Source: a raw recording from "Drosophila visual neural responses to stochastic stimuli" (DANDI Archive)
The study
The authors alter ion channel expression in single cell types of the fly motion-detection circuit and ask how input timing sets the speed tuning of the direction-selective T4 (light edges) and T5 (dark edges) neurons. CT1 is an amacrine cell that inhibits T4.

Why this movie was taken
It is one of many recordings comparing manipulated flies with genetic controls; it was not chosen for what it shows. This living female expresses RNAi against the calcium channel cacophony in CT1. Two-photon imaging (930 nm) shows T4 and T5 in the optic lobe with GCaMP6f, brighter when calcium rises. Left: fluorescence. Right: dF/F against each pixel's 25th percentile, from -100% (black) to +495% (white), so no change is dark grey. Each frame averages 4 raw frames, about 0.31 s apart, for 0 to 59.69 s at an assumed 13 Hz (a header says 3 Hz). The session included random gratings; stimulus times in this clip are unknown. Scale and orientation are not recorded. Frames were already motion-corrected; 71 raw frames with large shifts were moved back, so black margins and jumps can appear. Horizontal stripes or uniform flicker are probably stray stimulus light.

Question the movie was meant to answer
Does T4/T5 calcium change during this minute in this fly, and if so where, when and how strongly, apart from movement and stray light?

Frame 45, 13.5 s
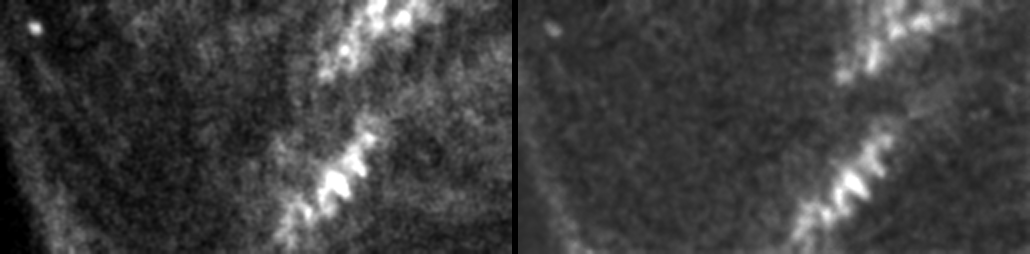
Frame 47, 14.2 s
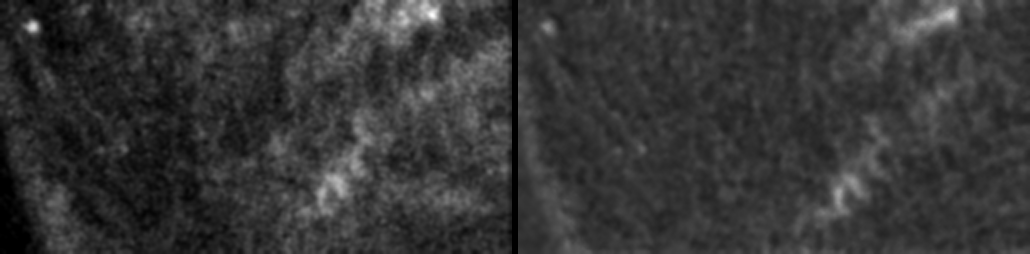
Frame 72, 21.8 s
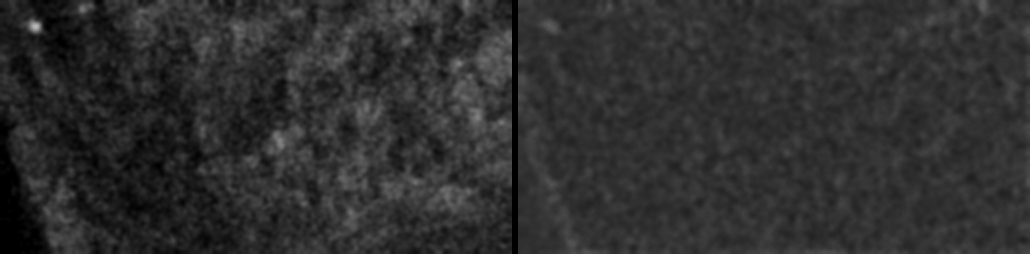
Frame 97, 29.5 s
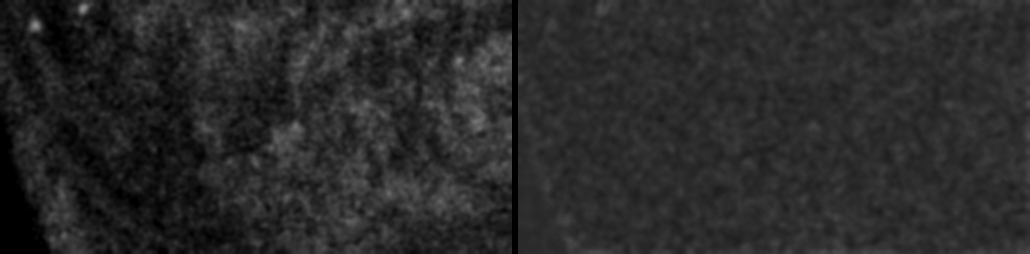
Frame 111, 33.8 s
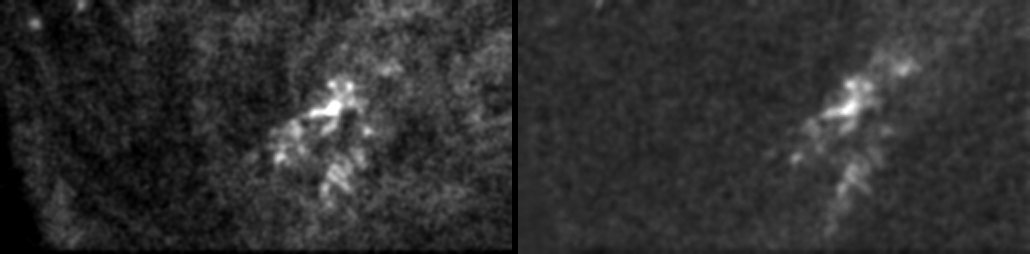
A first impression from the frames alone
Bands active in opposite sweep directions appear to interleave, and the weak reversed sweep reuses the strong reversed band. At 13.5 s two parallel oblique bands are active with a quiet strip between them. At 33.8 s, when activity runs the other way, the main band lies largely in that strip. The weak sweep at 45.8 s lights up the same oblique line as the one at 33.8 s. From established knowledge, T4 and T5 subtypes with the same preferred direction share a lobula plate layer, and opposite directions occupy neighbouring layers. Alternating bands would fit layers, but two bands for one direction flanking one for the other needs a further explanation, such as a second neuropil, a folded layer or an oblique section. This goes beyond noting that the bands are separate.

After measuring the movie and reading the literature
Opposite sweeps light neighbouring lobula plate layers
When activity sweeps one way across this fly's motion-sensing brain region it lights two stripes, and when it sweeps back it mainly lights the stripe between them; two of the three stripes swap in the same way in all five flies that could be scored (two of them unmanipulated), as known layers for opposite motion would, while the third stripe matched in only three of five.

T4 and T5 cells each prefer one of four directions of motion, and their axons end in the lobula plate layer for that direction; the layers for front-to-back and back-to-front motion are neighbours (PMC5582866; PMC5997761). The first reader saw oblique bands that alternate with sweep direction and asked whether layers could explain two bands for one direction around one for the other.

What would settle that cannot be run: there is no stimulus log, z-stack, layer marker or repeated trial. Two results also limit the claim. The strong reversed sweep lights part of the lower flanking band, and the weak sweep at 46 s lights the upper flanking band as much as the middle one (53 and 55%).

The bands themselves are real. Key frames align to within 2 px. The first sweep has peaks at -20 and +20 px with a trough between; the reversed sweeps peak near that trough. Single frames show the same, so the maximum maps did not create it. Within the bands activity moves right in the first event and left in the reversed ones.

The other flies explain most of the pattern. Activity rises near 12, 24-25, 34-35 and 46-47 s in most movies, which suggests one stimulus sequence. In 5 of 5 scored flies, two of them controls, the lower band prefers the first event and the middle band the third, with opposite sweeps in 5 of 5. I placed these bands by hand on the same events. In the held-out events the lower band leads in E2 in 5 of 5, but clearly in only 3, and the middle band leads in E4 in 4 of 5, other2 going against. Independent pairs of events give agreeing direction maps in 6 of 6 movies, above displacement nulls. Whole-map correlations were less clean. I infer, at about 85%, that these two bands are the neighbouring layers for opposite horizontal directions.

The upper band makes the pattern look unusual and does not behave consistently. It prefers the first event in 3 of 5 flies, reverses in control other4 and is about equal in control other5; in other3 it answers all four events. A dendritic neuropil in the plane is likely; other layers, head tilt, polarity and an RNAi effect are untested.

The source paper could not be opened. The nearest paper opened, PMC5047565, already shows direction-specific sublayers in T4/T5 terminals. Only the ambiguous upper band is left, so I score this low.

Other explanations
1) In-plane registration error: offset 15-25 px against residuals of at most 2 px; under 3%. 2) Axial movement showing a different plane at each event: cannot be tested without a z-stack. Large shifts accompany both strong events; key-frame template correlations are 0.77-0.83 against about 0.85 when quiet. The 5-of-5 repeat argues against it for the lower/middle swap (about 5%), less so for the upper band. 3) Contrast polarity or stimulus position instead of direction: needs the stimulus log, not stored. Sweep reversal argues for direction, but E2's direction is not settled: rightward in the lower band in 3 of 4 (main, other3, other4; not other5, r -0.13; other2 too weak). About 10% for the pair, 50% as a contribution to the upper band. 4) Head tilt recruiting alternating layers, as diagonal motion recruits two (PMC5047565): about 15% for the upper band; its sign differs between flies. 5) CT1 cac RNAi: the lower/middle swap is present in 2 of 2 scored controls, so not needed. For the upper band, E1>E3 holds in 3 of 3 RNAi flies and 0 of 2 controls; with five flies, hand-placed bands and unmatched planes this is not evidence of an effect, but it is not excluded. 6) Projection or averaging: four-frame averaging and maximum maps blur time and widen bands and so raise overlap. They cannot create the trough, which is present in single displayed frames. The 25th-percentile dF/F panel was not used.

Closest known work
Nearest: PMC5047565 (opened by passages): two-photon imaging of T4/T5 terminals shows specific lobula plate sublayers for each cardinal direction, and diagonal motion activating parts of two. Same: direction-specific bands in one plane. Differs: gratings, no travelling front. PMC5582866 (opened by passages): states, citing Maisak et al. 2013, layer 1 front-to-back, 2 back-to-front, 3 upward, 4 downward. Same: neighbouring layers for opposite directions. Differs: single-column stimuli. PMC5997761 (opened by passages): same layer assignment, plus T4 dendrites in medulla layer 10 and T5 dendrites in lobula layer 1, a likely source of extra bands. Maisak et al. 2013 was not found. Left as new: only the ambiguous upper band.

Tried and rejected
Whole-region map correlations do not always separate directions: E1/E3 is negative only in this movie (-0.16) and positive in the other five (0.11 to 0.39); same-direction E1/E2 is -0.00 in other2 and E2/E4 is 0.21 in other4. Whole-field peak-time slopes agree in sign for E1 (positive in 6 of 6) and E3 (negative in 6 of 6, but -0.03 in other4); E2 is negative in 4 of 5 and E4 is positive in other4. These mix neuropils, so I used within-band slopes instead, which also have failures: E1 in the middle band of other4 (r 0.04), E4 in the middle band of other4 (-0.10) and lower band of other3 (0.02), and no consistent sweep in the upper band of other5. E2 at 24 s is too weak in this fly's bands (17, 7, 2%) to be a useful repeat. Frames are 8-bit, display-scaled and clip at the brightest spots.

